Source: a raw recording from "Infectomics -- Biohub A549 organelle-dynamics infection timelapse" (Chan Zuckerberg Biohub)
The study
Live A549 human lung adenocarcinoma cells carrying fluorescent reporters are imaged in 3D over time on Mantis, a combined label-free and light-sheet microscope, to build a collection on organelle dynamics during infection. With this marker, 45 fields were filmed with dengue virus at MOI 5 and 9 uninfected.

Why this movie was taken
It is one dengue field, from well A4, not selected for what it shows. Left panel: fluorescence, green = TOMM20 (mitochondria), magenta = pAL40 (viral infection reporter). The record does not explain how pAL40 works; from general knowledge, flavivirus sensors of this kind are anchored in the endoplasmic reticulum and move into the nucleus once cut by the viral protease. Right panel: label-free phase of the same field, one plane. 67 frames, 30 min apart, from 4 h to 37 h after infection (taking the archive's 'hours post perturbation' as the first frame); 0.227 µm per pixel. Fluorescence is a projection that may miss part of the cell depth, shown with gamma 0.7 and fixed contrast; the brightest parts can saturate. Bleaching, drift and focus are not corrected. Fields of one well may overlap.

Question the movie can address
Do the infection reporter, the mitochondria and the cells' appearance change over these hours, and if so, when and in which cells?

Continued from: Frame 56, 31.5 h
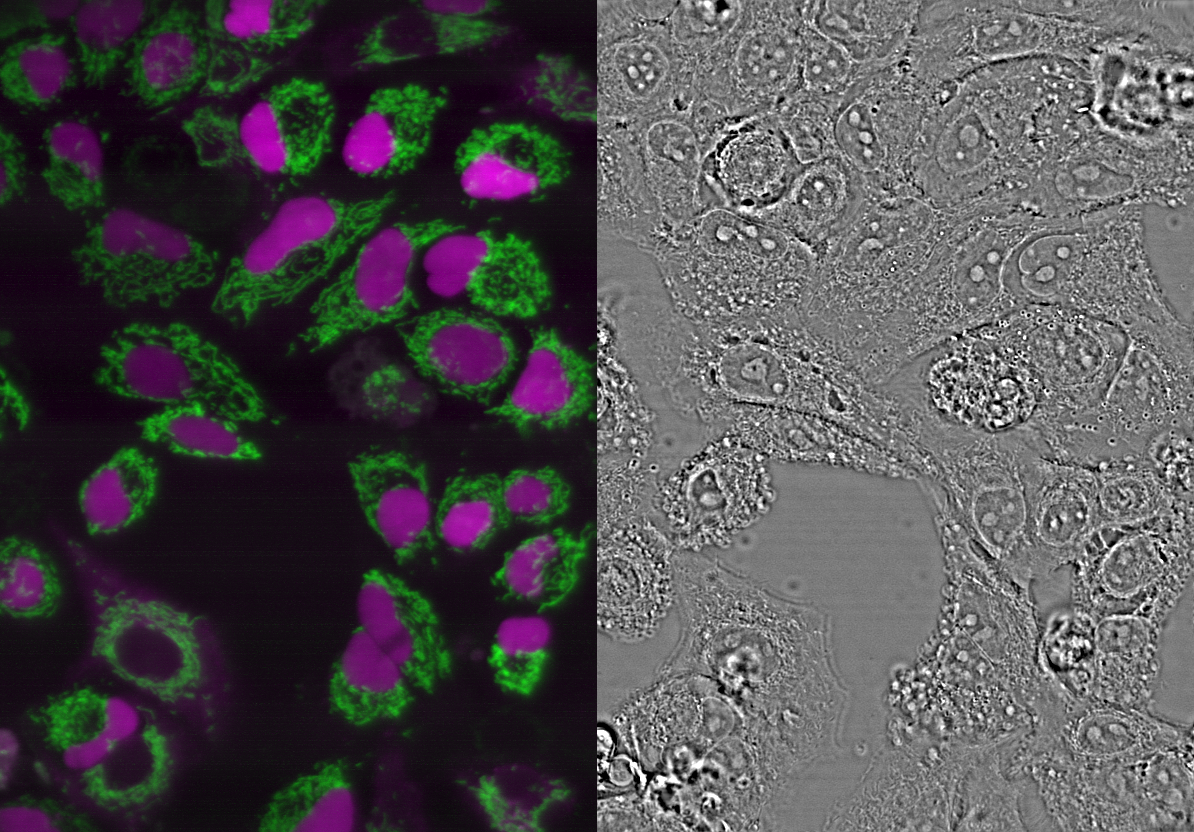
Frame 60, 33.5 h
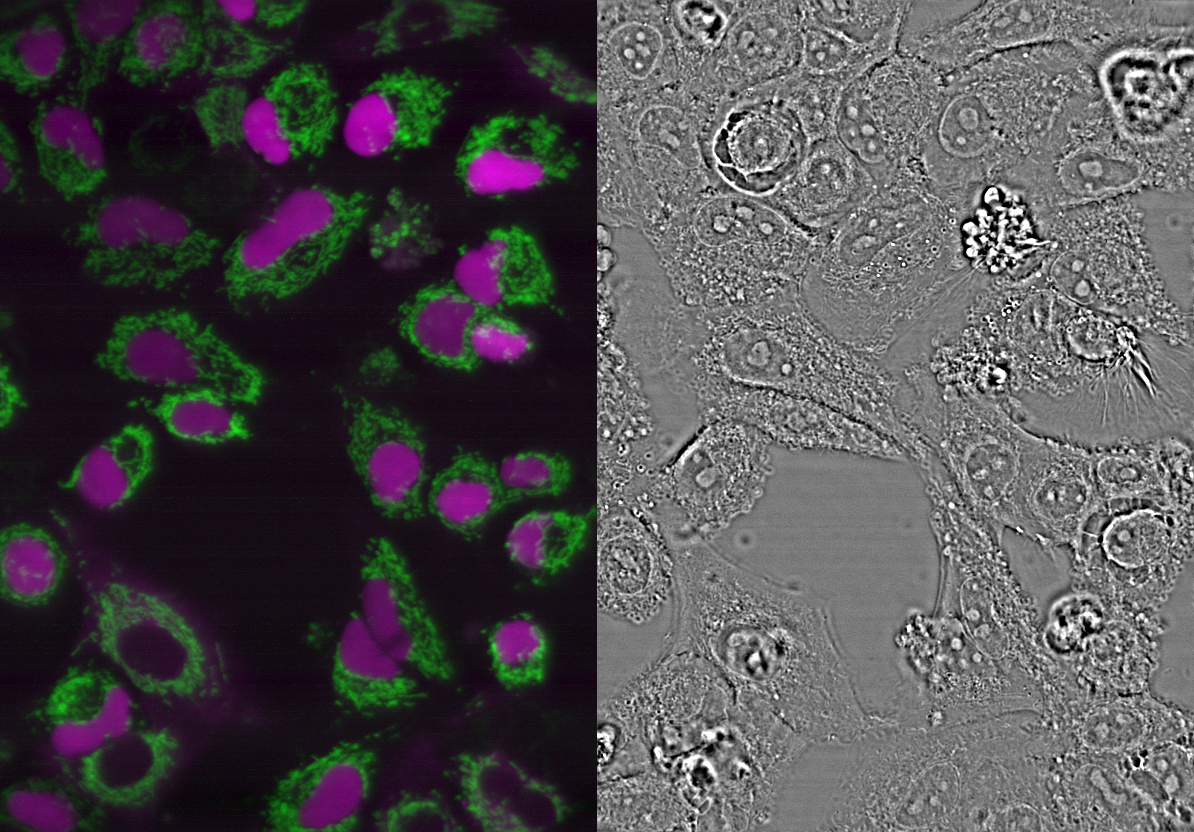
Another strongly networked cell dies abruptly and a neighbour starts to contract, while the other survivors hold their plateau. The upper mid-island cell with an oval, reporter-filled nucleus is spread with filamentous mitochondria at 32.5 h. By 33.0 h it is blebbing and both markers have vanished; by 33.5 h it is a compact cluster of blebs with TOMM20 puncta and faint pAL40. Because some signal returns, the cell probably lifted partly out of the imaged depth, so earlier sudden losses need not all mean membrane failure. The fragmented mitochondria and blebbing favour apoptosis.

At the right, a cell retracts between 33.0 and 33.5 h, leaving dense retraction fibres. Its smaller nucleus keeps concentrated pAL40, so the envelope is probably intact; early apoptosis is likely, but simple detachment or pre-mitotic rounding remains possible.

The mid-island remnant loses diffuse reporter but retains a TOMM20 clump. The formerly vacuolated cell stays recovered, but in two other cells, one reporter-positive and one nearly unlabelled, clear crescent-shaped spaces now half-encircle a rounded nuclear region. The reporter-positive one keeps its nuclear signal and its mitochondria. Weak-reporter cells still show no nuclear enrichment. I see no division.

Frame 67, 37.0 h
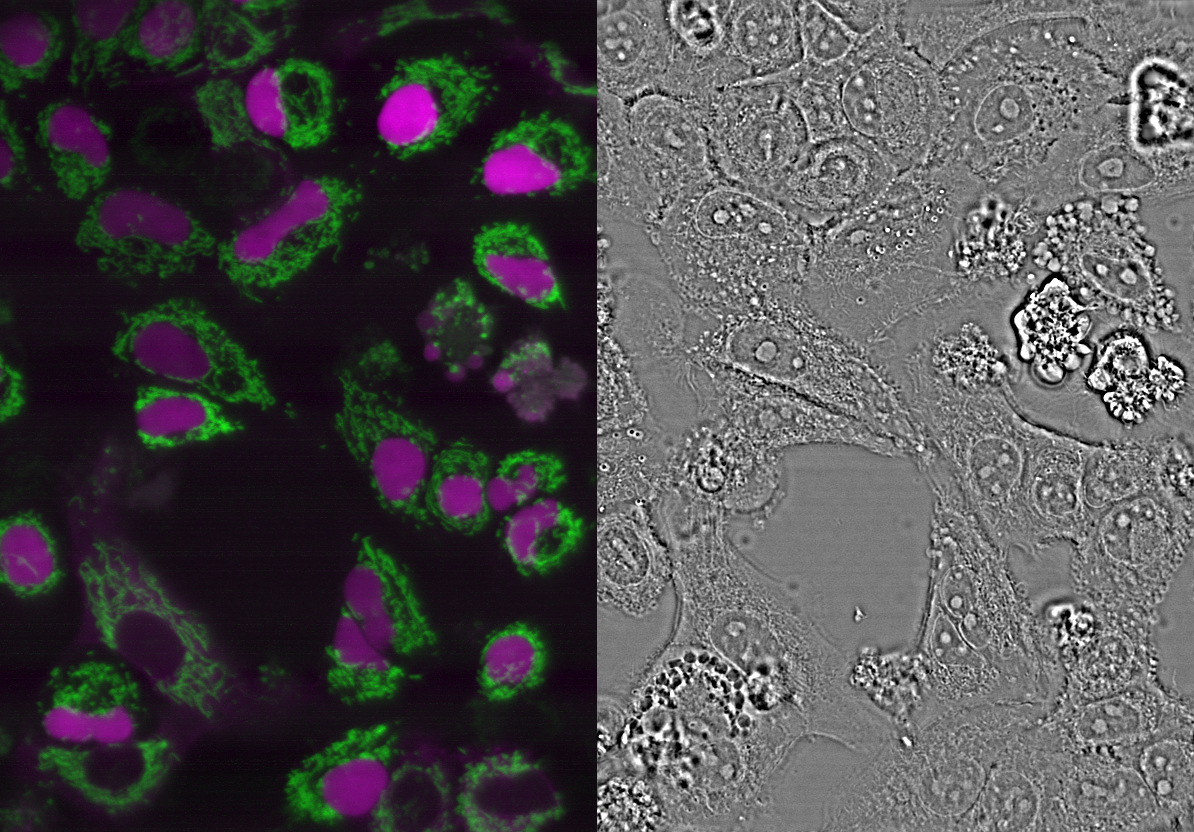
Cell death clusters on the right side of the island, while most other cells hold their state to the end. The retracting cell was dying, not preparing to divide: it shrinks by 34.0 h, then becomes a heap of blebs, its nuclear pAL40 spreading into them with some concentrated lumps. Its oval-nucleus neighbour is networked until 34.5 h and collapses at 35.0 h; by 36.0 h its TOMM20 is in puncta and its pAL40 in several separate rounded bodies, strongly suggesting apoptotic nuclear fragmentation. The cell at the gap's upper-left corner also collapses around 35.0 h, and a strongly nuclear lower-left cell loses its signal by 36.5 h, leaving blebs.

Two survivors look stressed. One beside the dying pair gains rounded blebs or vacuoles from 35.0 h, and the lower-left cell with the bar-shaped nucleus fills with vacuoles from 36.0 h; both keep nuclear reporter and organised mitochondria. The crescent-shaped spaces in the two earlier cells have closed by 37.0 h. The weak-reporter cell left of the gap instead stretches its mitochondria into long threads, its nucleus still only about half as bright as its cytoplasm. I see no clear division. Nuclear pAL40 thus precedes many deaths but does not time them. Uninfected fields show neither the nuclear reporter nor this late build-up of blebbed and vacuolated cells, so both probably follow from infection.

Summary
Dengue's protease, made from the viral genome at the ER, should free pAL40 to enter the nucleus if this reporter works like similar sensors. At 4 h, pAL40 lies in the cytoplasm and puncta, with some already in nuclei. From 7.5–8.5 h, strong expressers gain nuclear signal while their cytoplasmic signal falls. By 17.5 h most visible expressers are strongly nuclear, and survivors then stay nuclear to the end. In three uninfected fields the reporter stays mainly perinuclear to 37 h, while two further dengue fields show the same shift, so it accompanies infection.

Cells divide often until about 20 h, then only occasionally, at 22.5–24 h (a nearly unlabelled cell) and 27–28 h. Mitosis disperses nuclear pAL40, and daughters usually recover it within about an hour, so the released pool is probably re-imported. From 14.5 h cells die one by one, several of them on the right side late in the movie. They bleb, their mitochondria clump or break into puncta and, in some, the nucleus fragments, which suggests apoptosis. Survivors keep networked mitochondria to 37 h, so neither viral exposure nor nuclear reporter leads to general fragmentation in this field. TOMM20 dims similarly in uninfected fields, so that loss is probably bleaching.

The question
The movie answers it largely when set beside the uninfected fields. The reporter clearly changes: compare 4.0, 10.5 and 17.5 h. In two strong expressers the nuclear-to-perinuclear ratio rises from about 0.55 at 4 h to about 1 at 7.5 h and above 5 by 13 h; uninfected cells followed over the same hours show no such rise. The shift spreads to dimmer cells, but some weak-reporter cells never show it (lower left, 25.0 and 37.0 h). Mitochondria change transiently in mitosis and vacuolation, and drastically in dying cells, while survivors' networks persist at 37.0 h. Cell appearance changes through rounding at division, scattered death from 14.5 h (17.5, 25.0, 37.0 h) and vacuolation in a few cells. Uninfected cells also divide and occasionally die, but the late build-up of blebbed and vacuolated cells, strongest after about 30 h, appears in all three dengue fields and in none of the three uninfected ones, which share one well. Nuclear reporter preceded many deaths but did not predict their timing. Which individual cells are infected still needs an independent infection marker.

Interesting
First, cells with strong nuclear pAL40 divide, and their daughters quickly refill their nuclei. Since the signal appears only in dengue fields, infected cells probably pass through mitosis and may hand viral material to both daughters. The divisions are certain; infection of each cell is not. Lineage tracking followed by staining for dsRNA or NS3 would test it.

Second, two weak-reporter cells, one beside the gap and one below it, never enrich pAL40 in their nuclei, and by 37 h the first has mitochondria drawn into long threads. They may be uninfected, resisting infection, or expressing too little reporter. Reports disagree on what dengue does to mitochondria: elongation that favours replication (PMC8540793), or mitofusin cleavage and impaired fusion, shown in A549 cells (PMC4696832). Thread length alone therefore cannot say whether this cell is infected. I am confident of the pattern but not its cause; viral antigen staining and mitochondrial length measurements would help.

Third, one cell vacuolated from 25 h and largely recovered by 31.5 h, clear spaces opened and closed around the nuclei of two others, and another is heavily vacuolated at 37 h. Large vacuoles also appear late in the other dengue fields and not in the uninfected ones, so infection probably promotes them. Zika causes ER-derived vacuoles in other cells (PMC6971992), which makes ER swelling plausible, but endosomes are not excluded. ER and endosome markers could identify the compartment.

